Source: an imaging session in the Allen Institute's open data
# Deep in visual cortex, different neurons dominate rest and running

About half a millimetre below the surface of this mouse's primary visual cortex, the busiest neurons were among the least visual. While the animal sat still, one cell in eight produced about half of all the calcium activity, largely regardless of what was on the screen. About a second before the mouse began to run, these cells started to fall quiet. A much larger group, nearly silent until then, took over and reported the visual scene with sharp selectivity.

The handover is easy to miss in an average. Running raised the total activity of the population only 1.4-fold. Inside that figure, one group rose fivefold and the other fell by nearly three quarters.

## The circuit and the experiment

The cells lay 434 to 514 micrometres deep, which in a mouse most likely means upper layer 5, perhaps with the lower edge of layer 4. Layer 5 is a main output of the cortex. Its pyramidal neurons gather input from the layers above and send axons to other cortical areas, the striatum, the thalamus and the midbrain. It contains several cell classes, and the genetic label used here marks excitatory neurons without telling those classes apart.

The mouse was a five-month-old male from the Allen Institute's V1 Deep Dive project, head-fixed, free to run, and given no task. For an hour it saw drifting gratings that filled the screen or a small patch, sparse light and dark squares, two sets of photographs, a two-minute film, and five minutes of plain grey. It ran for 28% of the time, at a median of 23 centimetres per second, and was fully still for 57%. Its pupil had twice the area during running.

A two-photon microscope imaged the calcium indicator GCaMP6s in six planes, six times a second. Many neurons appeared in several planes, partly because a faint image of one plane leaked into the others, so the 906 cell outlines came to about 516 distinct cells. "Activity" below means the summed size of a cell's calcium transients per second, after removing the glow of the surrounding axons and dendrites, the neuropil. This measure favours bursts and misses many single spikes, so a silent cell may still be firing slowly. All measurements come from this one session, and other work is marked as such.

## A small group dominates the resting circuit

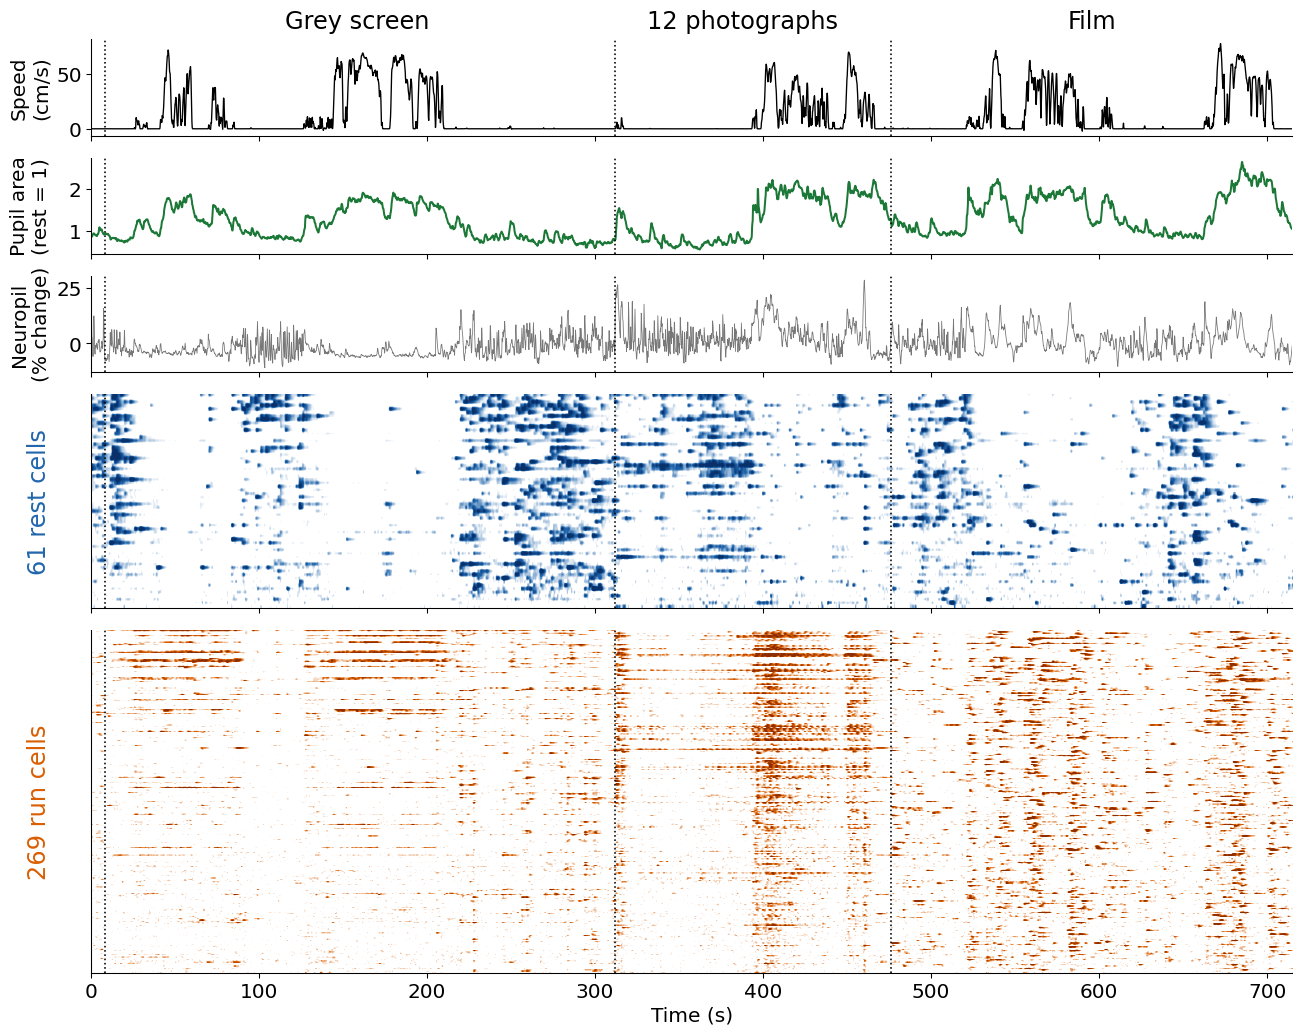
The figure shows twelve minutes of the session, with one row per cell and darker colour for stronger calcium signals. Over the whole hour, 61 cells (12%) were reliably more active in stillness and 269 (52%) during running, where chance would give about five of each. I call them rest cells and run cells. The other 186 lay in between, so the names may mark two ends of a continuum.

Rest cells supplied 57% of all activity in the still mouse and 11% in the running mouse. They included 19 of the 20 cells most active at rest. The average rest cell went from 2.8 large transients a minute in stillness to 1.0 during running, while the average run cell went from 0.3 to 1.4. The contrast was starkest on the grey screen. There the rest cells produced 410 large transients in 137 seconds of stillness, and 6 in 103 seconds of running.

The roles lasted. Of the cells that qualified as rest cells in the first half hour, 92% leaned the same way in the second, as did 99% of run cells. Movement of the brain is an unlikely cause, because rest cells stayed quiet for seconds after the wheel stopped, and running silenced them during some stimuli but hardly at all during another. In 55 of the 61, even the uncorrected fluorescence fell during running. The size of the group is less certain than its existence: other measures of activity admit as few as about 30 cells, supplying a third of the resting activity.

The resting tissue was also restless as a whole. On the grey screen the neuropil surged about 30 times a minute in stillness and only 4 times a minute during running. This resembles the well-known change from slow, synchronised cortical activity in quiet waking to steadier activity in arousal. Rest cells probably burst most easily in the slow regime, although they followed it loosely. Their activity rose about 40% at the peak of a surge, and the mean correlation between two rest cells was only 0.07. They shared their active periods but mostly fired at different moments.

## Running amplifies the majority only when there is something to see

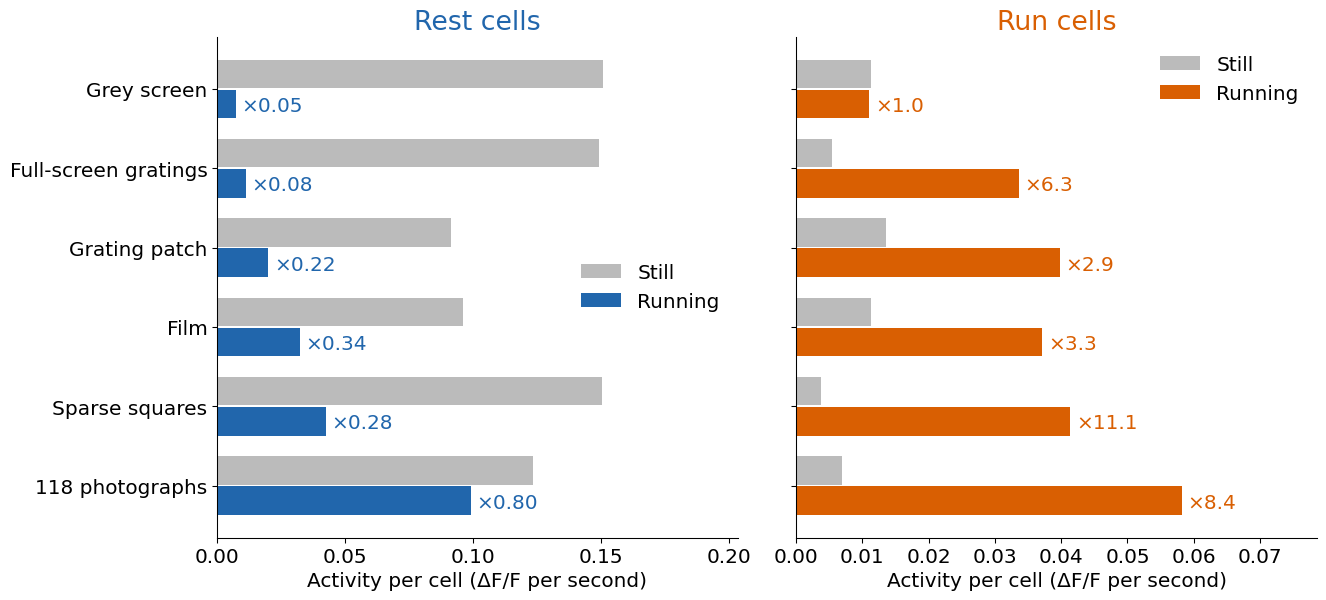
Each pair of bars compares stillness with running, for cells classed by their behaviour during the other stimuli. On the grey screen, run cells as a group gained nothing from running. A handful, described below, rose sharply, while the others together lost about 40% or more of their little activity. With a stimulus, run cells gained about threefold for the grating patch and the film, sixfold for full-screen gratings, eightfold for the 118 photographs and seven- to elevenfold for the sparse squares. The largest ratios are the least certain, because these cells did so little in the still mouse. The Institute's own activity estimates, which retain more neuropil, give gains of about two to three, again with none on grey.

The sign of running's effect on the whole population therefore depended on the screen. Running cut total activity to about a third on grey and raised it 2.5-fold during the photographs. Most run cells behave as though arousal multiplies their visual input and adds no drive of its own. Excitatory cells in the upper layers are also more strongly modulated by running during stimulation than in darkness (Pakan and colleagues, 2016, PMC5030095). Stronger thalamic input, altered inhibition and direct neuromodulation could each provide the gain, and this recording cannot separate them.

Rest cells were not simply switched off. Running left them 5% of their activity on grey, 8% during full-screen gratings and 34% during the film, but 80% during the 118 photographs, when about a third of them favoured particular pictures. These changed three times a second, but pace alone is not the explanation. During a loop of just 12 photographs shown equally fast, running left rest cells only about a third of their activity. Arousal seems to remove their spontaneous bursts while leaving them able to answer some visual input, perhaps when it is varied or new.

## A few cells prefer running past a blank screen

Eighteen cells (3.5%), most of them run cells, broke this pattern. They were strongly active when the mouse ran in front of the grey screen, and together they supplied 55% of the little activity left in that condition. The behaviour recurred in both of the main running spells on grey and was visible in their uncorrected fluorescence.

Patterns quieted them as a group, but unevenly. In the running mouse they kept about 60% of their grey-screen activity during the grating patch and the 118 photographs, 44% during the full-screen grating blocks, a quarter during the film and only 7% during the sparse squares. Across the whole population, suppression by gratings was uncommon: 33 cells (6%) were less active during gratings than in the grey gaps between them, and 11 met a stricter standard. Eight of the 33 belonged to this small group, where about one would be expected. Yet about as many of the eighteen were excited by full-screen gratings.

Some of these cells resemble the suppressed-by-contrast neurons known from elsewhere in the visual pathway. My guess is that they receive excitation linked to arousal together with visually driven inhibition. The amount of contrast cannot be the whole story, because the sparse squares, which left about 95% of the display grey, quieted them most.

## The switch follows arousal and is slow to reverse

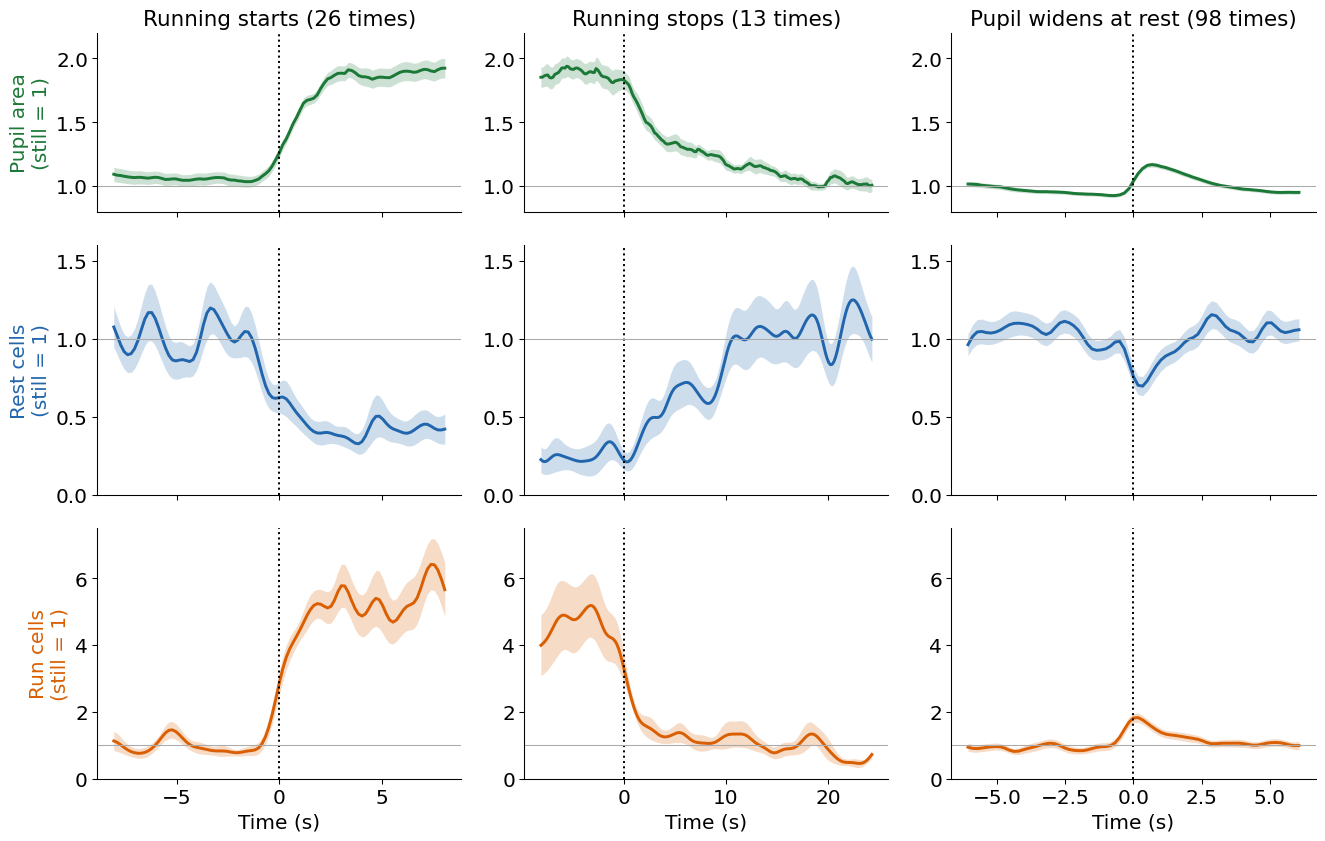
The curves show means and standard errors around changes of state. Rest cells had already dropped to 61% of their usual level in the last second before the wheel turned, with a fall in 20 of 26 starts. The pupil began to widen at about the same time. Two seconds into the run, rest cells were near 40% and run cells had reached their full running level.

The return was lopsided. Across 13 clean stops, run cells lost most of their extra activity within about two seconds. Rest cells stayed at a quarter of their usual level for those two seconds and needed about ten to recover, while the pupil slowly narrowed. For a few seconds after each run, neither group was very active.

A small version of the switch occurred without any running. On 98 occasions the pupil widened briefly, by about a fifth in area, while the wheel stayed still. Rest cells then dipped by 22% and run cells rose by 61%. Small movements of the face, body or eyes may have accompanied these moments. Pupil size alone does not seem to be the cause. In the minute after the last stimulus, when the wheel was no longer recorded, the pupil grew fivefold, presumably because the screen went dark. Rest cells carried on at 1.2 times their usual level.

In other mice, brief dilations track noradrenaline-releasing axons in the cortex, and the sustained dilation of running tracks acetylcholine-releasing axons (Reimer and colleagues, 2016, PMC5105162). A modulator that arrives just before movement and fades slowly would explain the timing of the rest cells. The faster decline of the run cells hints that they depend on a second signal, tied more closely to movement. Neither transmitter was measured here.

## Running makes responses more repeatable

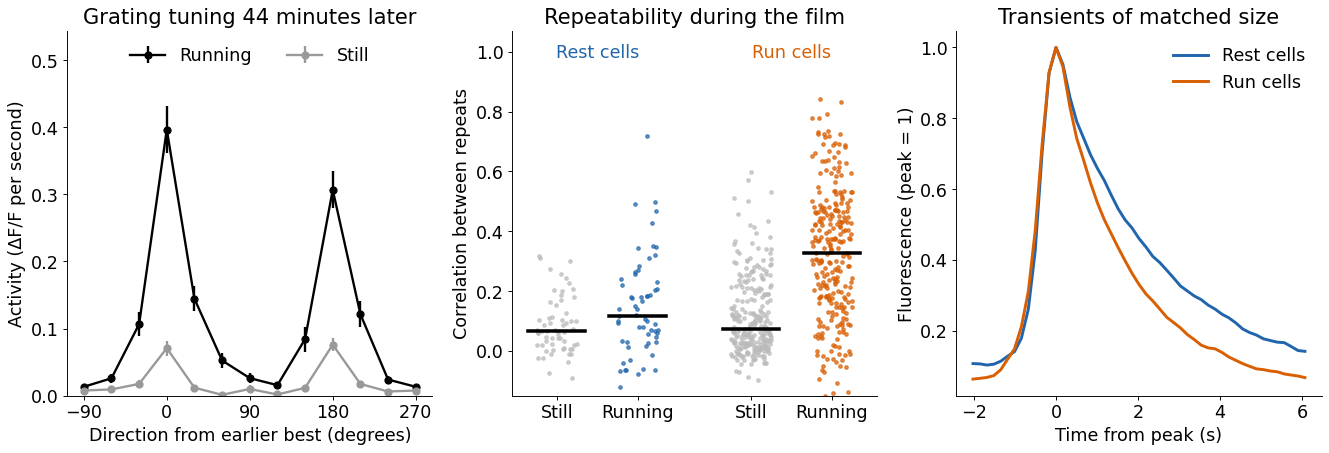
The standard visual properties were all present. Of the 516 cells, 78% followed the film, 54% were tuned to full-screen gratings, 37% to the grating patch and 37% to the photographs. Only 17% had a receptive field that the sparse squares could map.

A single cell in the still mouse was nonetheless a poor witness. For the same 70 seconds of film, the median correlation between two viewings was about 0.08 in stillness and 0.27 during running. Run cells went from 0.07 to 0.33, and rest cells only from 0.07 to 0.12 (middle panel). Greater reliability during running has also been found in a larger Allen Institute survey (Christensen and Pillow, 2022, PMC8967903). Here it probably arises because responses grow large enough to stand clear of both spontaneous activity and measurement noise.

The resting circuit was far from blind, however. The whole population identified which of six orientations a full-screen grating had on 89% of still trials, against 94% of running trials and a chance level of 17%. Weak responses spread over hundreds of cells were enough for so coarse a judgement.

Running may also have widened the area over which cells summed their input. Leaving out the rest cells, a full-screen grating evoked 43% as much activity as the patch in stillness, and 83% as much during running. That agrees with the known weakening of surround suppression by locomotion (Ayaz and colleagues, 2013, PMC3661981). The Institute's activity estimates did not show the difference, so I regard it as tentative.

## Orientation preference is stable, and direction preference is weak

The full-screen gratings were shown in two blocks 44 minutes apart. Of 183 cells tuned in the first block, 66% preferred exactly the same orientation in the second, against 17% by chance, and 83% were within 30 degrees. The same stripe width, out of two, was preferred by 87%. Tuning curves agreed about as well between blocks as within them, with correlations of 0.54 and 0.55. Film responses were slightly less alike between early and late viewings than between interleaved ones, 0.31 against 0.38, but the mouse also ran less late in the session.

Direction of motion was a different matter (left panel). In the second block, a grating at right angles to a cell's earlier favourite evoked just 6% as much activity, whereas the favourite drifting backwards evoked 77%. Only 59% of cells still favoured the same one of the two directions, little better than a coin toss. Just 14% of all tuned cells had a statistically clear direction preference, or about a quarter after allowing for changes in arousal between trials.

The reversals probably reflect two similar responses trading places by chance. Each grating appeared only about four times per block, and direction preference was no more consistent within a block than between blocks. The sharp orientation peaks sat in the same place in stillness and running. They are likely set by each cell's wiring, which arousal scales without rearranging. The gratings drifted at only one cycle per second, and faster motion might reveal more direction selectivity.

## Many of the unselective cells are among the busiest

Only about one cell in twenty showed no selectivity for any of the stimuli, or one in ten by a stricter standard. One might expect these to be faint cells that rarely fire, and about half were. The others were rest cells, with a median of about three large transients a minute, several times the rate of the typical cell. Among the 300 or so cells with the clearest signals, most of the unselective ones were rest cells. Neurons that never fired would probably have gone undetected, so these fractions describe active cells only.

Rest cells as a group were weakly visual. Only 20% were tuned to full-screen gratings, against 71% of run cells. Yet half of them followed the film to some degree, and they had mappable receptive fields nearly as often as run cells did.

They also looked different. Their transients took 1.7 seconds to decay by half, against 1.2 seconds in run cells, even at matched size (right panel above). When quiet, they were about 9% brighter than their surroundings, against 3% for run cells. They made up 15% of cells in the upper three planes and 6% in the lower three, although fainter signals at depth could account for much of that gap. They were not clustered across the field, and their cell bodies were not detectably larger.

One explanation is that they form a burst-prone class of pyramidal neuron near the top of layer 5, firing on internally generated input until arousal changes their firing mode. If arousal turned their bursts into steady single spikes, calcium imaging would overstate their silence.

A duller explanation is that they carry more indicator, which would brighten them, slow their transients and inflate their share of the signal. Brighter cells did have slower transients throughout the population, and at matched brightness the difference in decay was about halved. Extra indicator would not by itself reverse their relation to running. By number, they still produced a third to a half of all transients in the still mouse, depending on how small a transient is counted. Some related indicator lines show abnormal cortical events (Steinmetz and colleagues, 2017, PMC5604087), so an effect of the indicator on the cells themselves cannot be excluded.

## What this means for the layer's output

In this mouse, the strongest signals in the deep cortex changed in both source and content within seconds. At rest they came mainly from a small set of neurons whose bursts said little about the screen, with a faint but accurate visual message underneath. During running they came from a broad population with stable, sharp preferences. If rest cells and run cells send their axons to different places, arousal would also change which parts of the brain receive bursts from this layer. That is a guess, and electrical recordings from neurons with known targets could test it.

